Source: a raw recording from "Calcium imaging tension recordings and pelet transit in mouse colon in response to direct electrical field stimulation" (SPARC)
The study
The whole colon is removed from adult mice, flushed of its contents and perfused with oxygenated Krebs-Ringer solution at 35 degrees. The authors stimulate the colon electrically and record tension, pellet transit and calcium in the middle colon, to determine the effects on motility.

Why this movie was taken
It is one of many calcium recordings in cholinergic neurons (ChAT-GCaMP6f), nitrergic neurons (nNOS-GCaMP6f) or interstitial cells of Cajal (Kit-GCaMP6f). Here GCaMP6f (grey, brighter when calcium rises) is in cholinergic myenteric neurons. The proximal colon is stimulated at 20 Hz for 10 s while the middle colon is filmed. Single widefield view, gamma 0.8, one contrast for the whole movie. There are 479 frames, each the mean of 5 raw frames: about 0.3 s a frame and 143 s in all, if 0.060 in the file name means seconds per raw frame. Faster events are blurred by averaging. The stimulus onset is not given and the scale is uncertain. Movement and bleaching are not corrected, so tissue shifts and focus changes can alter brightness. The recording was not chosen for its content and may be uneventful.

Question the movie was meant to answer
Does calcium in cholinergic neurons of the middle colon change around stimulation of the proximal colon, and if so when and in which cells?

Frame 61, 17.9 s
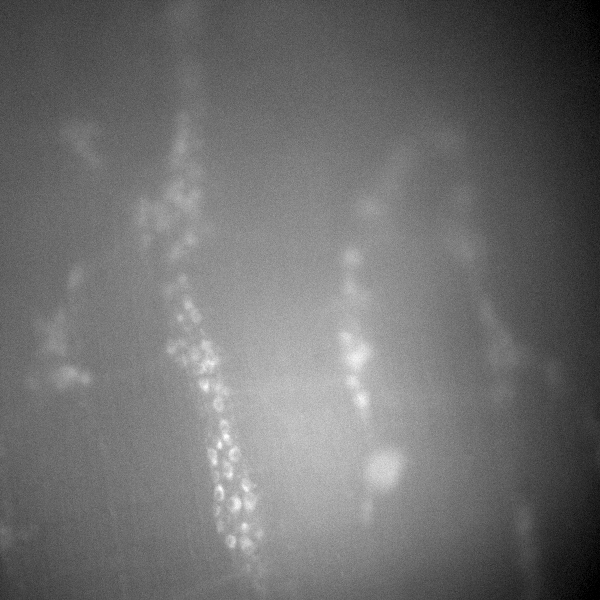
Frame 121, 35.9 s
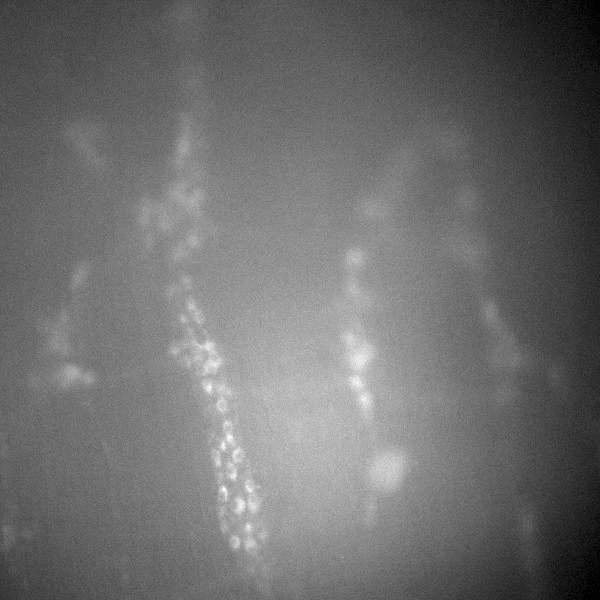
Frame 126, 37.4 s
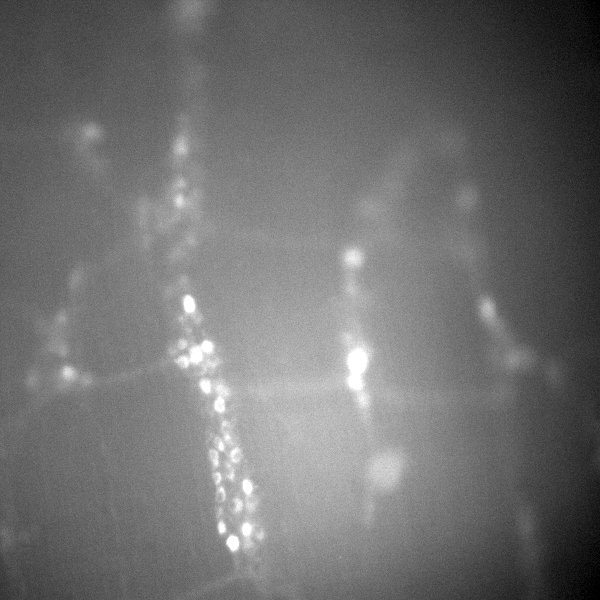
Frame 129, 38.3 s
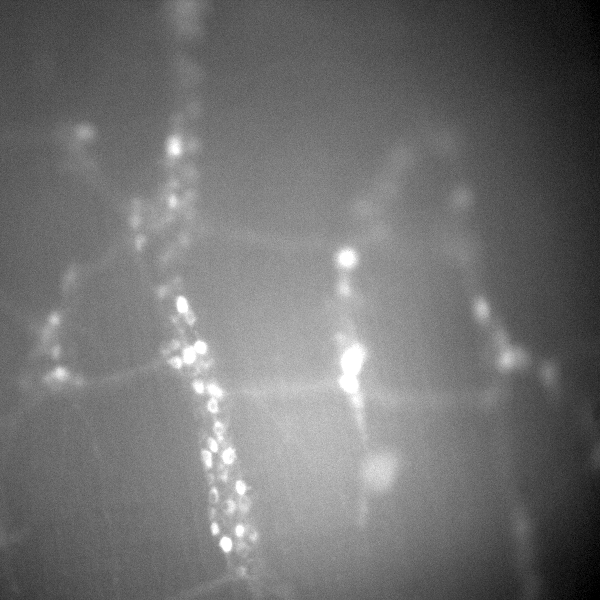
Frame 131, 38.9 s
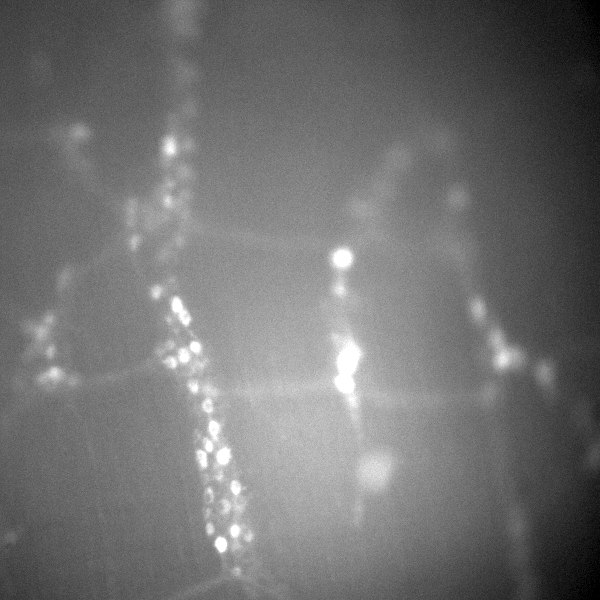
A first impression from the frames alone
The neurons that later fire together are early evoked responders, suggesting a fixed assembly. The soma in the upper pair and the soma near the opposite end of the sharp ganglion are both intensely bright at 37.4 s. They are bright together again at 67.0 s and 101.1 to 102.0 s, and the notes place two opposite-end cells in the 116.4 s volley. Cells near both ends also took part in the loose cluster at 18 to 20.5 s, so the grouping may predate the event. Cells between them often stay quiet, so this is not local spread. Inference: these neurons share a selective input, probably from long interneurons, which the evoked event also uses. It is not an invariant pair: the end cell also bursts alone near 28 s, and the upper cell revives at 48.8 s without an equally clear partner.

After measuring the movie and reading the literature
Two distant gut neurons often fire together
In one recording of one mouse colon, two nerve cells at opposite ends of a ganglion flashed together, to within about half a second, in 7 of the first cell's 11 spontaneous flashes, more than chance predicts, but this does not show a fixed group of cells chosen by how early they answer the stimulus.

What speaks against the finding comes first. It rests on one field, about four episodes and a pair chosen after being seen. The one other ChAT movie that could be measured shows no excess synchrony (1 vs 3.6). The decisive tests, repeated stimuli, a long baseline and hexamethonium, cannot be done on this file, and a direct before-after test was not run.

Within those limits, the co-firing is real. After non-rigid registration, the upper soma U1 and the soma E at the opposite end of the ganglion rise within one frame of each other in 7 of 11 spontaneous U1 events and 7 of 18 E events. Circular shifting predicts 1.35 (p 0.010, FWER 0.018), local jitter 2.99 (p 0.0055, uncorrected). Neighbouring somata stay nearly flat at those frames, so neither focus nor light spread explains it. Averaging five raw frames hides any order below about 0.3 s but cannot create coincidence between distant cells. Automated cell choice weakens the pair (FWER 0.17; not in the top seven) and suggests partners in flanking ganglia, of which R1-L1 varies from FWER 0.038 to 0.80 between versions.

A shared input to U1 and E is the best reading. That it is synaptic, or comes from long interneurons, is inferred. Slow shared excitability after the contraction explains part: events bunch in epochs, and four of nine volleys have lags of 2-3 frames.

The claim of a fixed assembly of early responders is not supported. Early response is common: 17 ROIs in the ganglion rise in frames 123-125, and 10 of the 17 have at most one spontaneous event. E is among the later of them. Similar evoked onset does not predict pairing; the weak correlation runs the wrong way. The soma at the edge of the bright group is not a significant partner, and two cells that ignore the stimulus may also pair. Membership varies: E bursts alone near 28 s, and U1 fires without E at frame 164.

Nor is the group shown to predate the stimulus. For 11 active cells, coincidences are 4 vs 4.7 before and 73 vs 29.9 after. The early window is short and the image less sharp, so this does not prove that stimulation caused synchrony either.

The nearest paper opened, PMC11937701, the likely source, describes recurring evoked subtypes and mostly uncorrelated spontaneous activity. In the passages read it does not examine synchrony after stimulation. Coordinated enteric firing is well known, so what is new is small and unreplicated.

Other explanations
1. Chance overlap of two bursting cells, helped by picking the pair after seeing it (about 15%). For: FWER 0.17 with automated seeds, absent from the top seven pairs in a check. Against: the shift test keeps each cell's bursts, FWER 0.018.
2. Slow shared excitability epochs rather than a precise common input (about 20%). For: events cluster at frames 200-225, 318-349, 385-408; the jitter null (2.99) is above the shift null (1.35); four of nine volleys have 2-3 frame lags; the population excess was not tested against jitter. Against: U1-E beats jitter, p 0.0055 uncorrected.
3. Mechanosensory co-activation by movement (about 8%). For: the tissue moves strongly near frame 190 and oscillates afterwards. Phase was not tested. Against: smaller oscillations occur before the stimulus without measured synchrony.
4. Fixed assembly of early responders, the first reader's reading (about 7%, a stricter version of the best explanation). For: U1, E, R1 and L1 all respond by frame 125. Against: so do many silent cells (10 of 17 with at most one spontaneous event); rank does not predict pairing; before the stimulus coincidence is at chance; E fires without U1 in 11 of 18 events.
5. Focus shift, light spread or registration artefact (about 2%). Against: flat neighbours. The real focus jump at frame 211 does make false coincidences in many cells and was excluded from the U1-E test.

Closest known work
NEAREST: PMC11937701 (opened). Same preparation and stimulus; recurring evoked subtypes; spontaneous activity called mostly uncorrelated. Left as new: above-chance co-firing of one distant pair, and possibly flanking cells, in the minute or so after the contraction.
PMC4639702 (opened, passages): GCaMP3 in mouse colon, clustered firing in CMMCs, and event-sequence plots proposed for studying associations between individual neurons. Differs: within CMMCs, not isolated volleys afterwards.
PMC8365335 (opened, passages): synaptic spontaneous transients in ChAT-GCaMP6f neurons, isolated or clustered in time. Differs: no cross-cell synchrony in the passages read.
PMC6391068 (opened, passages): connectivity by focal stimulation, large neurons operating in synchrony in hexamethonium; cites Spencer 2018 for synchronized ~2 Hz firing. Differs: evoked, nifedipine, room temperature.
PMC8355373 and PMC7418536 (not opened; abstracts): ~2 Hz coordination in propulsion or motor complexes. Differ: motor-complex rhythm, not sparse volleys.

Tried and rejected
The first registration call failed and was rewritten. The first automated scan of the other movies gave edge and movement pseudo-cells with spuriously perfect synchrony and was discarded. The masked re-scan of 0126 still included drifting cells, so 8 cells were kept by eye. ROI pairs about 13 px apart (n2/n3, two U1 seeds) coincide strongly but may be one cell or bleed-through; they are only a positive control, and they inflate the population totals in a check (156 vs 70.8), which are therefore not used. A count error in my first draft is corrected: eight, not nine, early cells had no spontaneous event. Not run: a direct before-after test, population jitter, movement phase, un-averaged frames.

DISPLAY AND AVERAGING. Each frame is a mean of 5 raw frames (about 0.3 s), so firing in sequence within that time looks simultaneous; averaging cannot make independent distant cells coincide. Widefield blur can mix neighbours, not somata 245 px apart. Gamma 0.8 and 8-bit saturation distort amplitudes, not event times. The 143 s excerpt limits the baseline to about 35 s.

